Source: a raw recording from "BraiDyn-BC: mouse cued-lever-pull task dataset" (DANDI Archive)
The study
Water-restricted, head-fixed mice learn over 15 sessions to pull a lever with the right forelimb within 1 s of a tone and hold it for a water drop, while calcium activity is imaged across the dorsal cortex.

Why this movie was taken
It is one of many recordings in a collection relating cortex-wide activity to movement and learning; it was not chosen for what it shows and may be uneventful. Awake female VGluT1-Cre::Ai162 mouse VG1-GC#99, 147 days old, training day 13 of 15. Wide-field imaging through intact skull of GCaMP6s in excitatory neurons: population activity, not single cells. Olfactory bulbs top, visual cortex bottom, left hemisphere left. Left panel: blue-excited fluorescence, fixed contrast. Right panel: blue minus violet dF/F (reduces blood-flow signals; some remain on vessels), relative to each pixel's 25th percentile in this clip, -9.8% (black) to +31.1% (white). Clip 0-59.4 s, 199 frames about 0.3 s apart, each averaging 9 raw frames, so faster events are blurred. Motion-corrected by the authors; scale not recorded. Tones (0.2 s) at 3.9, 8.6, 13.6, 18.4, 23.2, 28.0, 33.0, 37.8, 42.6, 47.3, 52.1 and 56.9 s, all missed, no water; no pulls or licks detected. Load-sensor body movement 0.2-0.6 (session average 1).

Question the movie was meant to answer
How does activity across the dorsal cortex vary over time and between regions, and does it relate to the tones or body movement?

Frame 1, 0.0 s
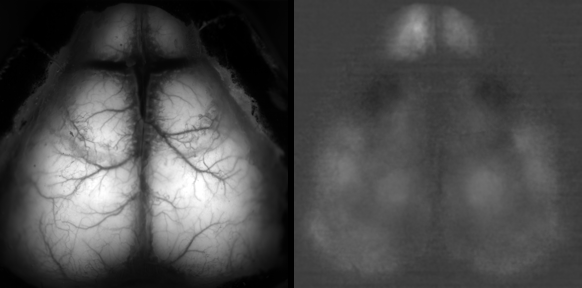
The dorsal cortex of an awake, head-fixed mouse is in a quiet, spontaneous state, but its regions are not equally active. Its two hemispheres hold frontal motor areas, somatosensory areas behind and lateral to them, midline retrosplenial cortex and posterior visual cortex, with the olfactory bulbs in front. Excitatory neurons carry GCaMP6s, which brightens when spiking and synaptic input raise calcium. Each point pools many cells and their neurites, and the sensor's slow decay smooths brief bursts. Thalamic input, long-range cortical and callosal connections, and arousal normally coordinate these areas, often symmetrically.

The experiment asks whether this activity follows tones, movement or internal state. The mouse is well trained, but will miss all twelve tones here, so sound and small body movements can be examined without detected pulls or reward.

The first tone is 3.9 s away, so it cannot explain the present pattern. The bulbs are most elevated, perhaps from sniffing-related input to mitral and tufted cells. Paired patches in posterior medial cortex, probably parietal or adjoining somatosensory, and lateral somatosensory cortex are modestly raised, whereas both anterolateral frontal areas lie below their own baseline. This bilateral symmetry suggests shared network drive, although residual blood-flow signal could contribute.

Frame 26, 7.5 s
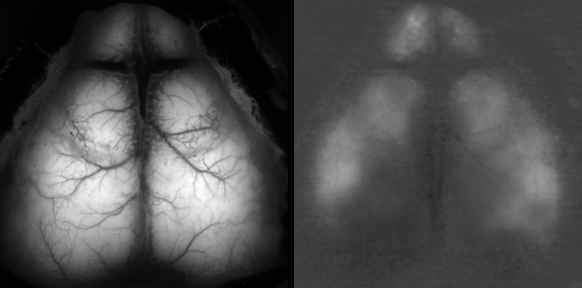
The dorsal cortex is moving through a series of bilateral activity patterns, many lasting less than a second, so the quiet is behavioural rather than neural. First nearly the whole sheet sinks, with frontal and lateral areas about 6-7% below baseline at 0.6 s. Within 0.3 s anterolateral frontal cortex swings to about 15% above it, joined strongly by posterior visual cortex at 1.2 s, while central somatosensory cortex stays low. By 2.4-3.6 s this has largely reversed: activity occupies central sensorimotor and posterolateral areas, and anterolateral frontal cortex is weak. Such alternation probably reflects competing networks coupled through long-range, callosal and thalamic connections.

Medial parietal-somatosensory and retrosplenial cortex brighten in the 0.3 s that begins with the first tone, visual cortex climbs most on the left by 4.5 s, and frontal and visual cortex are both raised about 1.2 s after the tone. A similar frontal-visual pairing preceded the tone, so one trial cannot show that sound caused it. Frontal and lateral somatosensory cortex, probably including whisker and face areas, peak at 6.0 s and are again co-active now while medial posterior cortex is low. The olfactory bulbs dimmed and recovered on their own schedule, peaking at 6.9 s; whisking with sniffing could link them to the lateral areas, but neither is measured here.

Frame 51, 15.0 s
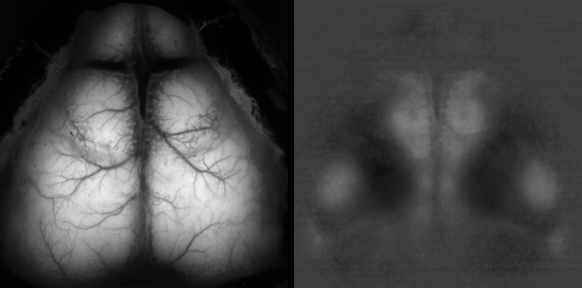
The cortex keeps switching between mirror-image networks, and the tones do not produce a consistent pattern. About 1.3 s after the second tone, frontal cortex falls well below its baseline while posterior visual cortex rises, whereas both rose at a similar delay after the first. By 10.2 s the low has spread across nearly the whole sheet. By 11.4 s the midline retrosplenial and medial frontal strip is active with visual cortex, and lateral somatosensory cortex is at a trough.

Lateral somatosensory cortex recovers, dips again at 12.6 s, then climbs to the strongest activity so far. It is already rising at 13.2 s, before the third tone, is bright together with medial frontal cortex as the tone sounds, and peaks near 30% above baseline at 14.1 s. These are probably the whisker sensory and motor areas, which are densely connected [PMC5196025], so whisking could recruit both. The tone cannot have started the climb, though it may have added to it. By 15.0 s both foci persist more weakly, while the somatosensory-parietal cortex between them is suppressed.

The bulbs are bright at 9.9 s while lateral somatosensory cortex is low, weakening my whisking-with-sniffing link.

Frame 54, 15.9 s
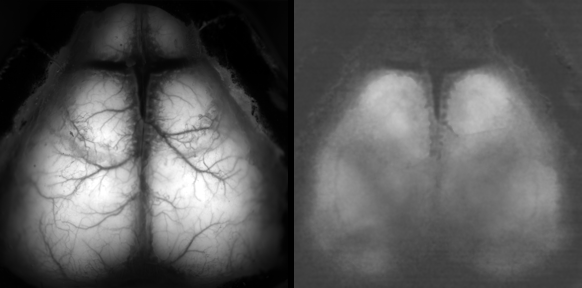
The cortex switches from separate foci to a shared, nearly cortex-wide activation. Within 0.3 s, the anterolateral frontal areas join the medial frontal foci, and the somatosensory-parietal cortex recovers from suppression to around or above baseline, more slowly on the left. Posterior visual cortex also rises, strongest on the left at 15.6 s, then fades as frontal cortex intensifies and lateral somatosensory cortex brightens again at 15.9 s.

Frontal, visual and lateral somatosensory areas can therefore be raised together, so the opposition I described earlier is not obligatory. A common drive, perhaps an arousal fluctuation acting through thalamus or neuromodulators, probably lifts the whole sheet while local circuits set the regional peaks. The first step is faster than typical blood-flow changes, though the sharp posterior edge of the right frontal focus follows a vessel.

The third tone ended about 1.5 s before this rise, making a direct sensory response unlikely. The bulbs stay near or below baseline, so they do not share the surge.

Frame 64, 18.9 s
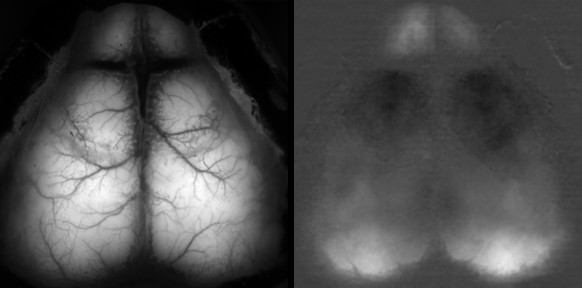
The cortex runs through another whisker-like network cycle and ends with its balance shifted from frontal to visual cortex. The broad activation collapses by 16.5 s, and lateral somatosensory cortex reaches a trough at 16.8 s while anterolateral frontal cortex stays raised. By 17.4 s the lateral somatosensory and medial frontal foci are bright together, and by 18.0 s activity has broadened to include visual cortex. This resembles the 13.8-15.9 s sequence but needs no tone, which weakens the case that the third tone caused that pairing.

Visual cortex is already rising at 18.0 s, before the 18.4 s tone, left first and then strongest on the right. Frontal cortex drops below baseline between 18.3 and 18.9 s, so a tone contribution there cannot be excluded. Lost excitatory drive or local inhibition could explain the drop. The bulbs also rise, as at 9.9 s when frontal cortex was low and visual cortex high, so they may be tied to this state, perhaps through breathing or arousal.

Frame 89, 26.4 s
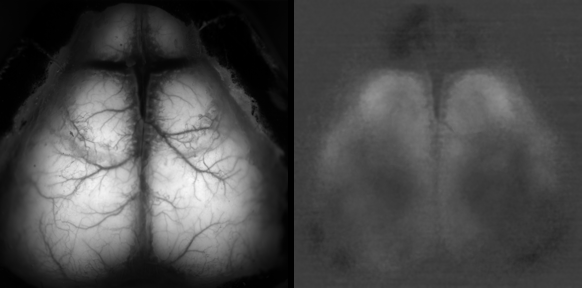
After its visual peak the cortex falls into a deep, nearly cortex-wide trough, then cycles between anterolateral, lateral and midline networks. At 19.2-19.8 s, starting about 0.8 s after the fourth tone, frontal and somatosensory cortex lie up to about 10% below baseline and only visual cortex, mostly on the right, stays raised. The fall is just as deep in the uncorrected fluorescence, so shared excitatory drive is probably withdrawn. By 20.1 s an anterolateral strip, probably orofacial motor and sensory cortex, returns while lateral somatosensory cortex is low; at 21.3 s the anterior half is raised and visual cortex has fallen. Frontal, lateral somatosensory and visual areas are again co-active at 22.5-22.8 s, before the fifth tone, so sound did not recruit them.

Anterolateral cortex is already declining when that tone sounds and is below baseline at 23.1-23.4 s while visual cortex stays raised. By 24.0 s the strip has recovered, but medial frontal and retrosplenial cortex dip. The fourth tone was also followed by low medial frontal activity, the third was not, so no reliable response emerges. Retrosplenial cortex rebounds with medial frontal cortex by 25.2 s, fitting their known midline coupling, and medial areas outlast anterolateral cortex at 26.1 s. Frontal cortex then leads while somatosensory-parietal cortex is low.

The bulbs are raised through the trough and low at 21.3 and 26.4 s, when frontal cortex is raised, but rise slightly with it at 25.5 s. This gives a state link only loose support.

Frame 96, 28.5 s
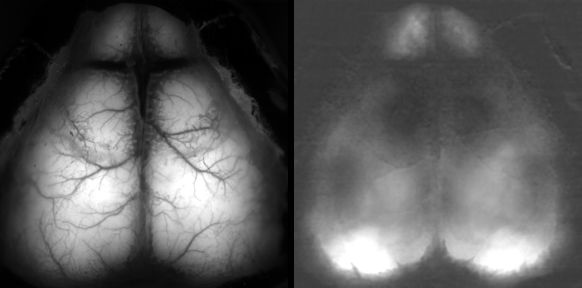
The visual cortex now enters its strongest activation so far, as the cortex repeats its front-to-back sequence. Medial frontal, lateral somatosensory and retrosplenial cortex lead at 26.7 s. Visual cortex joins by 27.0 s, left first, dominates both sides by 27.6 s while anterolateral frontal cortex falls, and reaches about 30% by 28.2-28.5 s. About two thirds of the left peak is already in the uncorrected fluorescence; blood-flow correction adds the rest. The rise precedes the 28.0 s tone, as at 18.0 s, so sound cannot have started it. Expectation of the nearly regular tones, an eye movement or an arousal shift could; no eye or pupil record is available here. Body movement is low, 0.2 of the session average, over 26-28 s and reaches 0.5 only in the next 2 s, so it does not visibly lead the wave. The slight shift of tissue edges outside the cortex is shared by the whole frame, as when bright visual cortex biases the motion correction, and is poor evidence of movement.

Around the tone, anterolateral cortex recovers from its trough by 28.2 s, and medial parietal-somatosensory patches rise by 28.5 s as medial frontal cortex dips. A tone contribution is possible, but medial frontal activity was already declining. The bulbs switch from low to high after the visual rise, again opposite to medial frontal cortex.

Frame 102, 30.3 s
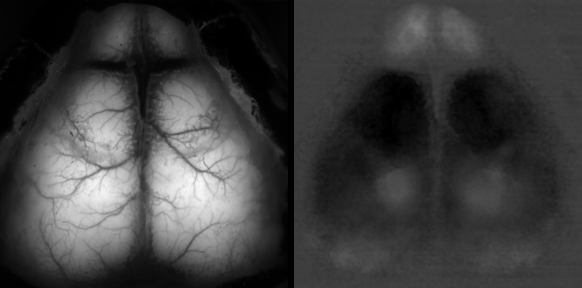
The visual wave drains away over about 1.8 s while frontal cortex falls into two separate troughs. By 29.1 s, medial frontal and lateral somatosensory cortex are low together, and paired medial parietal-somatosensory patches, possibly trunk or hindlimb cortex, stand out between them. The anterolateral, probably orofacial, strip then rises to a brief peak at 29.7 s. It fades, and by 30.3 s almost all frontal cortex drops to its deepest level of this interval, with lateral areas also low.

The first trough follows the 28.0 s tone by about 1 s, but the deeper second one comes about 2.3 s after it, well before the next tone. This favors recurring withdrawal of shared excitatory drive. The final drop is steep for GCaMP6s, but it is almost as large in the uncorrected anterolateral fluorescence, so blood-flow correction does not explain it. The medial patches persist through both troughs, suggesting separate input. The bulbs dim overall and do not regain their peak at the second trough, so their opposition to medial frontal cortex is only loose.

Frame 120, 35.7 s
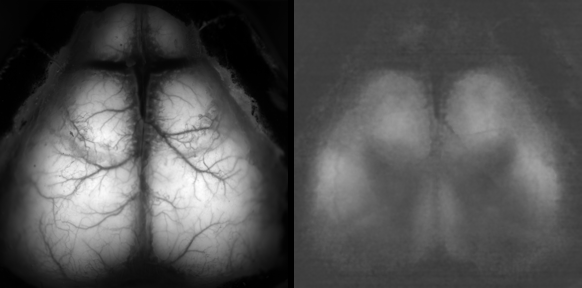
The cortex passes through two cortex-wide troughs, then rebounds through the whisker-like network. After the 30.3 s dip the anterolateral strip surges to about 19% at 30.9 s, but by 31.5-31.8 s nearly the whole sheet is below baseline, lateral somatosensory cortex deepest. Visual cortex recovers by 32.4 s and frontal cortex by 32.7 s. At the 33.0 s tone, the medial parietal-somatosensory patches and visual cortex are raised, while anterolateral cortex drops in the same 0.3 s as tone onset. By 33.9 s every region is lowered, frontal and anterolateral sensory cortex most, in the widest trough so far.

Lateral somatosensory and medial frontal foci reappear at 34.2 s and retrosplenial cortex joins by 34.8 s; activity sags at 35.4 s, then fills frontal cortex by 35.7 s. This near-global silence and rebound probably reflects synchronized loss and return of excitatory drive, as described in low-arousal states, though arousal is not measured here.

Low medial frontal activity has now followed five of seven tones within about 1.3 s, so my "no reliable response" may miss a weak tendency. The 31.5 s trough, 3.5 s after a tone, shows sound is not required. The bulbs are slightly raised in both troughs, supporting their loose opposition.

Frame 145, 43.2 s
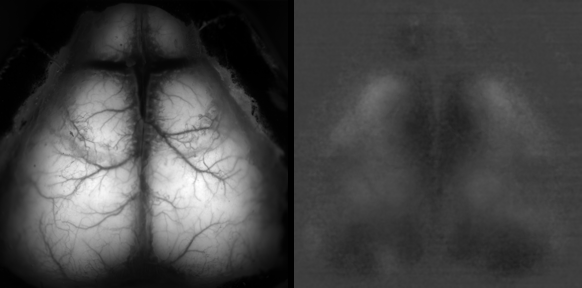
Visual cortex and the anterolateral, probably orofacial, strip now vary separately, showing that their pairing is flexible. The strip stands out at 36.9 s and 39.6 s while visual cortex is low, then both are active at 40.8 s. Visual cortex swings from a deep bilateral trough to about 17% within that last 1.2 s, with no tone since 37.8 s, so this surge is probably internally driven or linked to an unmeasured eye movement or arousal change. By 41.4 s the pair splits again: anterolateral cortex is deeply low while visual cortex stays modestly raised.

Retrosplenial cortex begins to rise by 37.5 s, before the eighth tone, visual cortex joins as the tone sounds, and both peak at 38.1 s. Sound may have added to this rise but did not start it. About 1.2 s after the tone, frontal cortex dips while the medial parietal-somatosensory patches stay raised.

By 42.3 s, just before the ninth tone, most areas are slightly below baseline. At 43.2 s, 0.6 s after that tone, medial frontal and visual cortex are below baseline, adding another case to the weak post-tone tendency, although medial frontal activity was already weak before the tone. The bulbs brighten slightly at 42.0 s but are not raised when medial frontal cortex is low at 43.2 s, which weakens the opposition I proposed.

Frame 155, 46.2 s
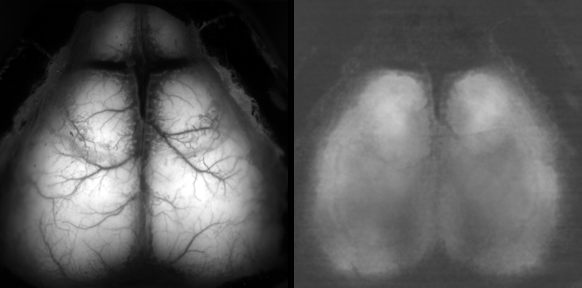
The cortex rebounds twice from low activity, first in a brief frontal-whisker burst and then in a slower rebuild. Visual cortex deepens its low by 43.8 s. At 44.1 s most areas are below baseline, the midline least. Within the next 0.3 s medial frontal, anterolateral and lateral somatosensory cortex surge together to about 17-19%, with retrosplenial cortex also raised, but by 45.0 s this has collapsed and visual cortex is low again. By 45.3 s medial frontal, lateral somatosensory and retrosplenial cortex are strongly active, while the sensorimotor cortex between them and visual cortex stay low. That gap fills on the left first, and by 46.2 s nearly the whole sheet is raised, frontal cortex most.

The second rebuild repeats the whisker-midline-first order of 34.2-35.7 s, but the 44.4 s burst includes anterolateral cortex from the start, so returning thalamic or arousal drive probably does not follow one fixed route. The raw fluorescence also brightens, supporting a calcium rise, though a vessel still edges the right frontal focus.

The burst comes 1.8 s after the ninth tone and the cortex-wide peak 3.6 s after it, too late for a simple sound response. The bulbs stay out of both.

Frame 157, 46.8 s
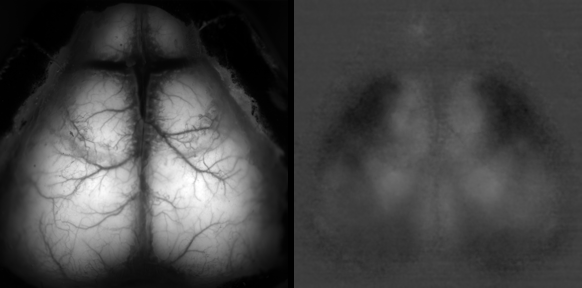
The cortex-wide surge collapses within 0.6 s, and the collapse is ordered rather than uniform. Anterolateral frontal cortex fades first and is well below baseline by 46.8 s, while medial frontal cortex declines more slowly and stays slightly raised. As frontal activity retreats at 46.5 s, the medial parietal-somatosensory patches hold their level on the left and brighten slightly on the right. They then stand out at 46.8 s as lateral and visual areas fall. Their persistence against the general decline, as at 30.3 s, supports a partly separate input.

Excitatory drive is probably withdrawn from anterolateral cortex, perhaps aided by local inhibition. The fall is steep for GCaMP6s, but it is equally large in the uncorrected frontal fluorescence, so blood-flow correction does not create it. After the 15.9 s surge, anterolateral cortex stayed raised, so the recurring build-up does not have one fixed ending.

The collapse comes 4.2 s after the ninth tone and precedes the next at 47.3 s, so sound does not explain it. The bulbs recover only slightly.

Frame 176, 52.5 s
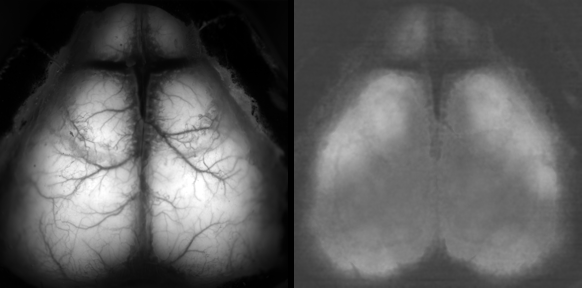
Each of the last two tones falls just before a broad, two-sided rise, but the cortex also passes through several patterns between them. At 47.1 s anterolateral cortex is still below baseline while the medial parietal-somatosensory patches peak; by 47.7 s, 0.4 s after the tenth tone, most areas are modestly raised. By 48.6 s the anterolateral, probably orofacial, strip and visual cortex are active while lateral somatosensory and medial frontal cortex are low, one more case of the weak post-tone tendency. Retrosplenial cortex joins the strip at 49.2 s. At 49.8 s anterolateral and sensorimotor cortex are deeply suppressed, with the midline strip spared. Activity returns by 50.1 s in frontal, lateral somatosensory and retrosplenial cortex. Anterolateral cortex then drops out again, leaving a somatosensory-parietal band at 50.7-51.0 s, and medial frontal, lateral somatosensory and visual foci follow at 51.6 s, before the next tone.

At 52.5 s, 0.4 s after that tone, the whole sheet is raised, most in frontal and anterolateral cortex. Sound-evoked arousal could add to these rises, but earlier tones gave different early patterns, and the second rise resembles the recurring rebuild after a trough. The bulbs rise slightly with both, so their absence from the earlier cortex-wide surges is not general.

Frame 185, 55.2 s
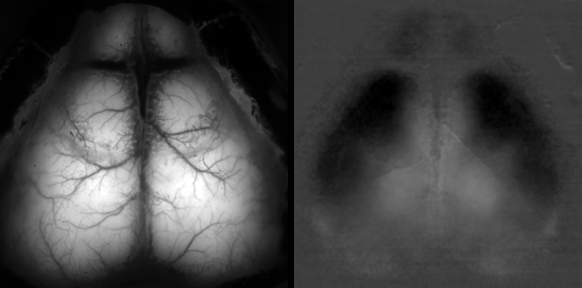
The cortex runs another build-up, then loses anterolateral activity while a medial territory stays active. The broad post-tone rise falls away within 0.3 s, faster than GCaMP6s decay alone readily explains, leaving mainly visual cortex raised. Frontal and anterolateral cortex recover by 53.4 s and peak at 54.0 s, while the medial parietal-somatosensory patches are low. That gap fills by 54.3 s, as at 45.3-46.2 s, and the whole sheet fades by 54.6 s.

By 55.2 s anterolateral frontal and lateral somatosensory cortex are deeply suppressed, but the midline strip and medial patches are raised, resembling the 46.8 s ending. Excitatory drive is probably withdrawn laterally while a partly separate midline-parietal input persists. Vessels edge these patches, but the same contrast is present in the uncorrected fluorescence, so blood-flow correction does not create it.

This trough comes 3.1 s after the eleventh tone and before the next, and frontal cortex was raised 1.3 s after that tone, weakening the post-tone tendency. The bulbs are low alongside frontal cortex, again against the opposition I proposed.

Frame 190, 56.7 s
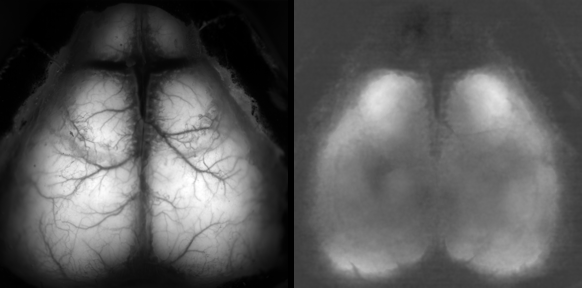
The cortex rebounds from the anterolateral trough, but by a different route from the whisker-midline-first rebuilds. At 55.5 s the suppression lightens in frontal cortex while its deepest part shifts back into lateral somatosensory cortex. By 55.8 s both have recovered, and the anterolateral, probably orofacial, strip and visual cortex lead. After a brief sag at 56.4 s, anterolateral frontal cortex surges on both sides to about 20% by 56.7 s with posterior visual cortex. The midline-parietal territory, dominant during the trough, stays only modestly raised.

Returning thalamic or arousal drive can probably enter through different networks, and this frontal-visual pairing resembles the one at 1.2 s. The first recovery is faster than most blood-flow changes, and the trough it starts from is as deep in the uncorrected fluorescence, so this is mainly a change in the calcium-dependent signal.

The rebound starts about 1 s before the 56.9 s tone, so sound cannot have initiated it; expectation of the nearly regular tones could contribute. The bulbs stay low throughout, sitting out this surge.

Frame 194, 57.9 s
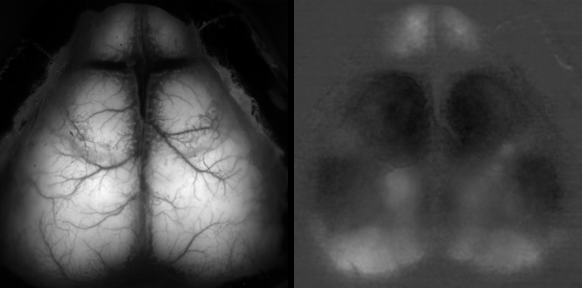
The cortex hands activity from front to back, then frontal cortex sinks into a deep bilateral trough. By 57.0 s the anterolateral frontal peak is already shrinking as activity spreads into lateral somatosensory cortex. At 57.3 s medial frontal cortex leads the decline while visual cortex and the medial parietal-somatosensory patches stand out, the left patch clearly the stronger by 57.6 s. Frontal cortex is at or below baseline by 57.6 s, and lateral somatosensory cortex joins it by 57.9 s as the posterior foci weaken.

Withdrawal of shared excitatory drive probably silences frontal and lateral networks, while separate input sustains posterior ones, as near 30.3 s. Frontal raw fluorescence also dims, supporting a real fall, although blood-flow correction contributes part of the visual rise. The load sensor averages 0.6 over these 2 s, its highest value so far, so a small movement or arousal change could accompany the switch.

The trough comes 1 s after the twelfth tone, another case of the weak post-tone tendency. The frontal decline is already visible in the frame spanning 0.1-0.4 s after tone onset, so sound could have started it only with a short delay. The bulbs brighten as frontal cortex falls, again fitting only a loose opposition.

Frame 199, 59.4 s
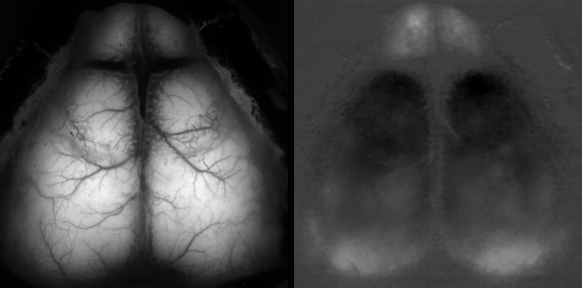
The frontal cortex flips between low and high activity in 1.5 s, while visual cortex stays raised throughout. At 58.2 s the anterolateral, probably orofacial, strip recovers but medial frontal cortex lags. By 58.5 s frontal and lateral somatosensory cortex are low again, sparing small paired foci in the strip. Medial frontal and lateral somatosensory areas then lead at 58.8 s, most of the sheet rises weakly at 59.1 s, and frontal cortex plunges by 59.4 s.

Shared thalamocortical drive may be waxing and waning at 1-2 cycles per second, though 0.3 s sampling barely resolves this. Load-sensor movement, 0.5-0.6 since 56 s, is among the highest of the clip, which does not favor a specially drowsy moment. The drops are fast for GCaMP6s but nearly as large in the uncorrected fluorescence, and the cortex shifts by only about 0.1 pixel, so blood-flow correction or image motion is unlikely to be the main cause.

These troughs fall about 1, 1.6 and 2.5 s after the last tone. Medial frontal cortex has dipped below baseline within 1.3 s of nine of twelve tones, against about half of randomly placed windows, so the post-tone tendency stays weak and could be chance. The bulbs stay bright through highs and lows, following their own state.

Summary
The dorsal cortex of this mouse stayed active without detected pulls, licks or reward. Excitatory neurons in frontal, somatosensory, retrosplenial and visual areas rose and fell in largely mirror-image networks (left-right correlation 0.9 or more), probably coordinated by callosal, thalamic and arousal-related input. Patterns often changed within 0.3-1 s.

Four states recurred. In one, lateral somatosensory, medial frontal and often retrosplenial cortex were raised together, probably as a whisker-midline network (13.8-14.1, 34.8, 45.3 s). In another, most of the sheet rose together (15.9, 46.2, 52.5 s). In the third, frontal cortex fell while posterior areas persisted or rose, as in visual cortex at 18.9 and 59.4 s. In the fourth, nearly the whole sheet sank below baseline for under a second (0.6, 10.2, 19.5, 31.5 and 33.9 s).

Recovery from troughs took different routes: whisker-midline areas first at 34.2 and 45.3 s, frontal and lateral areas together at 44.4 s, frontal and visual cortex at 55.8-56.7 s. The olfactory bulbs followed a looser schedule. GCaMP6s smooths spiking; the steep frontal drops are nearly as large in the uncorrected fluorescence, so blood-flow correction does not create them.

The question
The movie answers partly. Variation over time and between regions is clear: lateral somatosensory cortex peaks at 14.1 s, visual cortex at 28.5 s and anterolateral frontal cortex at 56.7 s, in different combinations.

No consistent tone response is visible. Visual waves began before the tones at 18.4 and 28.0 s, the whisker-area climb before 13.6 s and the frontal-visual surge before 56.9 s, and the 15.9 and 46.2 s surges came long after tones. Medial frontal lows followed nine of twelve tones within 1.3 s, but about half of random windows contain one, so this is a weak tendency at most. On day 7 the same mouse pulled after most tones, and its frontal and lateral somatosensory cortex rose about 7-8% around those events. Sound, movement and engagement cannot be separated there, but such a rise would have been detectable here.

Body movement stayed low (0.2-0.6 in 2 s averages). No single region tracked it beyond chance, but bins with more movement favored visual over anterolateral frontal cortex (rank correlation about 0.5). This comparison was chosen after seeing the data and failed in the same mouse on day 12, so it is tentative.

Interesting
1. Frontal suppression with raised visual cortex recurs, often with bright bulbs (18.9, 59.4 s). Displaced tissue edges accompany it, but the whole frame shifts about 0.1 pixel in step with the visual-frontal balance, as brightness-biased motion correction would produce, so the edges do not show movement. Small movements or an arousal shift could still drive the pattern. Confidence: moderate for the pairing, low for the cause. Test: align activity to full-rate load-sensor, respiration and pupil traces.

2. Whisker-midline activity precedes some cortex-wide surges (45.3-46.2 s, and 17.4-18.0 s), so this network may sometimes regain excitatory drive first. Confidence: low, since the 44.4 and 55.8 s rebounds took other routes. Test: measure lag across all sessions with whisker video, then silence whisker cortex.

3. Medial parietal-somatosensory patches stay raised during lateral or frontal troughs (30.3, 46.8, 55.2 s). Across the clip they vary with retrosplenial cortex (correlation 0.69) and hardly with anterolateral frontal cortex (0.15), suggesting partly separate input. Confidence: moderate that it recurs, low on mechanism. Test: map trunk and hindlimb responses, register to an atlas and record thalamic inputs.

